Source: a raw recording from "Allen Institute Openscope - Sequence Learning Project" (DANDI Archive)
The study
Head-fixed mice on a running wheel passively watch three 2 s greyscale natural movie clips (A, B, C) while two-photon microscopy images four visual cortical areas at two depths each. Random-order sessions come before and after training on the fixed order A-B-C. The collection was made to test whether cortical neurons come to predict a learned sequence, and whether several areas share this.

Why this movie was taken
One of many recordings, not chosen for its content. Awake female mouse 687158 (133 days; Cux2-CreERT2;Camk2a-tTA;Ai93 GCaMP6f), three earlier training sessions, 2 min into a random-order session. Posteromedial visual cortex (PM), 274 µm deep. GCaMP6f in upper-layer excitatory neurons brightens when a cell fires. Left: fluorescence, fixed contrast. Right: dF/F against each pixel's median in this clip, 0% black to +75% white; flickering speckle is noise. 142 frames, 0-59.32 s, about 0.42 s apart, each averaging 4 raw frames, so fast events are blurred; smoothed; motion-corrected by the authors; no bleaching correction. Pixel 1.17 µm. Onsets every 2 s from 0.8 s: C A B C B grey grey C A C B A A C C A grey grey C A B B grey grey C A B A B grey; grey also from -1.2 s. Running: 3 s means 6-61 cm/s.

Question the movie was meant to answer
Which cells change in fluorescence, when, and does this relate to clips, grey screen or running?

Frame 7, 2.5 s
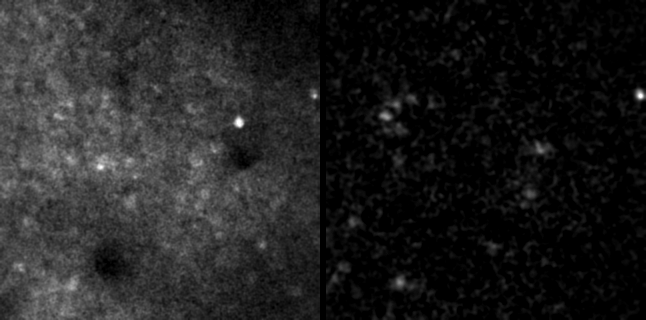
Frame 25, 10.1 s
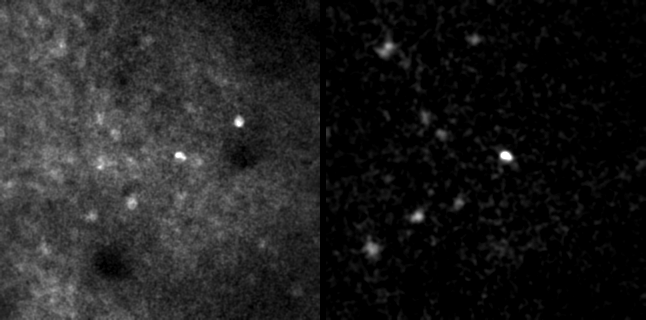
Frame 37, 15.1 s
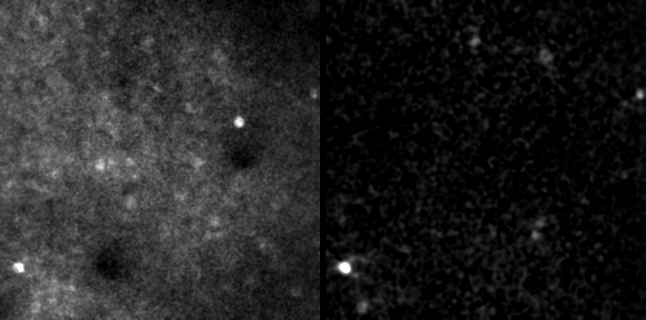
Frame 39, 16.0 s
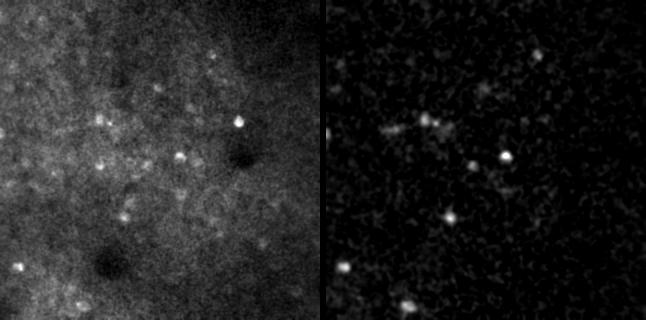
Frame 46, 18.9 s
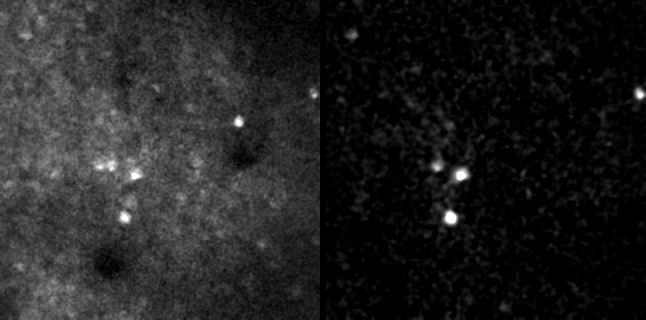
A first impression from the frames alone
What precedes clip C may decide which C neurons answer: one set after grey, another after a clip. Seen: C follows grey at 0.8, 14.8, 36.8 and 48.8 s and follows another clip at 6.8, 18.8, 26.8 and 28.8 s. The field-edge cell fires early in three of four grey-to-C presentations (0.8, 14.8, weakly 48.8 s) and was not seen in the four clip-to-C ones. The mid-C cell does nearly the reverse: it fires in all four clip-to-C presentations and in one of four grey-to-C. The central cell fires in three of four after clips and one of four after grey. The earlier notes called these misses failures or gain changes. Inference: adaptation, recovery during blank screen, or memory of the previous stimulus could route the same clip to different cells. In other work, cortical responses adapt to recent contrast and content. Limits: grey is always followed by C here, so a general grey-to-pattern onset response is not separable from C tuning; eight trials, sorted after the fact; running also differs.

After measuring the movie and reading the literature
Previous screen not shown to choose responding neurons
Three neurons in a mouse visual area did answer one film clip on different repeats, seemingly according to whether a blank screen or another clip came before, but eight repeats cannot separate this from ordinary hit-or-miss firing, and none of the three kept a strict version of the rule in a recording from the day before.

The test this finding needs, all C trials of the session fitted with pupil and running, cannot be run on one-minute excerpts. What can be run goes against it as a rule for the field and leaves one cell open.

The first reader's tallies are correct. The field-edge cell brightens in three of four C presentations after grey, doubtfully in the fourth, and in none of four after a clip. The cell below the lower vessel answers all four C after clips and one after grey; the central cell three and one. These are somatic calcium events: the field moves at most 0.3 pixel. Averaging four frames blurs onsets and display clipping flattens peaks, but neither would sort trials by what came before.

The conclusion does not follow. Cells here answer a clip on only some repeats, and three were picked after looking. Of 12 ROIs that answer at least three C presentations, two differ by three or more trials between grey and clip; relabelling the trials in all 70 ways gives 1.6 (p=0.40). The test finds a split planted in half of those cells 90% of the time, but is blind to one in a single cell.

rec_16015264 is the same mouse and field one day earlier and registers closely (r=0.96). There the edge cell answers both grey-to-C trials but also two of four clip-to-C trials, late in the clip. The other two ignore all six C presentations, four of which follow clips. Across the two days, the cells' preference for clips A and C is correlated (0.50 and 0.45, 28 ROIs), whereas their grey/clip preference is not (-0.25, 17 ROIs). The edge cell does not answer grey-to-A or grey-to-B clearly (0 of 4), so it is C-biased and not a plain onset cell.

Against this reading: pooled over both days the edge cell gives 6/6 after grey and 2/8 after clips at a low threshold (p=0.010, post hoc; 5/6 v 2/8, p=0.10, strict); five C-selective cells of the earlier movie lean the same way (p=0.067); and the mouse was still that day and mostly running here, so state could mask context.

The likeliest account is ordinary: sparse, clip-locked firing that varies between trials and days, as in mouse V1 (PMC8397750), partly with behavioural state (PMC9481246). The cause was not tested. Dependence on the preceding image is already known in visual cortex (PMC2860500; PMC2785877; PMC4537103). The record reports no such analysis, and no paper on this dataset was found.

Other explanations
(1) True history dependence (adaptation, recovery in grey, memory) in one or a few cells, chiefly the edge cell: about 15%. For: 6/6 v 2/8 above; its firing before 1 s was not clearly seen after any of 8 clip-to-C trials. Against: late responses after A and after C the day before; early response then weak (8% at 16.8 s) or already ramping before C (24.8 s).
(2) General grey-to-pattern onset response in the edge cell: about 3%. The day-before movie has grey-to-A (28.8, 48.8 s) and grey-to-B (34.8, 40.8 s): event sizes 2.7, 1.3, 2.6, 0.9, against 5.3 and 9.5 for grey-to-C. 0 of 4 pass the strict threshold.
(3) Running within the movie: Spearman over 8 C trials 0.26, -0.59, -0.01, none significant; mid-C's -0.59 (p=0.13) leaves room, as running is given only as 3 s means.
(4) Position in the minute: three of four clip-to-C trials are consecutive (18.8, 26.8, 28.8 s), and central is silent in the first three C whatever precedes; previous item and time are partly confounded.
(5) Processing: averaging 4 raw frames blurs onset by about 0.4 s and the median baseline is taken within the clip; neither can turn hits into misses by preceding item. Display clipping reaches 54% of central's pixels and 42% of edge's in the brightest frame, which flattens large responses only. Motion at most 0.3 px. About 1%.
(6) C-to-C carry-over at 28.8 s: mid-C is still decaying beforehand (z 6.0), but its peak at 29.9 s is a new event; central too starts from a raised level (pre z 5.8, 3.8).

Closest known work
Nearest for the explanation: PMC8397750 (passages read): L2/3 mouse V1, repeated natural movies; sparse episodes precise in movie time, varying in gain from trial to trial and week to week. Same: clip-locked episodes that come and go. Differs: V1, one movie, not sorted by preceding item.
Nearest for the claim: PMC2860500 (passages read): areas 17/18, response to a pattern depends on the preceding one, grey-to-pattern v pattern-to-pattern compared. Differs: multiunit, 250 ms static patterns.
PMC2785877 (passages read): anaesthetised cat V1, response to a letter carries information about the previous letter, only partly adaptation. Differs: flashed letters, short intervals.
PMC4537103 (passages read): mouse V1, a preceding flash alters the grating response 0.5 s later, orientation-specifically. Differs: gratings, V1.
PMC9481246 (passages read): Allen data, movie representation similarity falls when running or pupil changes. Differs: population level, no preceding-item analysis.
Abstract only: PMC8397766, drift of movie responses across sessions in V1; PMC3789212, contrast adaptation in mouse V1.
Left as new if true: the same in single PM cells with 2 s natural clips; not shown here.

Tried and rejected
Cells at (124,217) and (142,302) as alternative identities: do not match the reader's tallies. Population similarity within minus between contexts in the main movie: -0.17 (p=0.83) for 5 C-selective cells, 0.11 (p=0.17) for 26 ROIs. An early/late split of C trials is no stronger than the context split (0.5 v 1.0), so slow drift alone is not the better account. In two other mice no C-selective cells passed the strict rule, so they say little. rec_16015216 (fixed order, C always after B): edge and mid-C 0/10 above z 5 (mid-C 3.3 once); central one weak new event in C (z 3.9) and one starting in late B, which goes against 'central answers C after a clip', but registration is poorer (r=0.78) and two cells lie at the border.

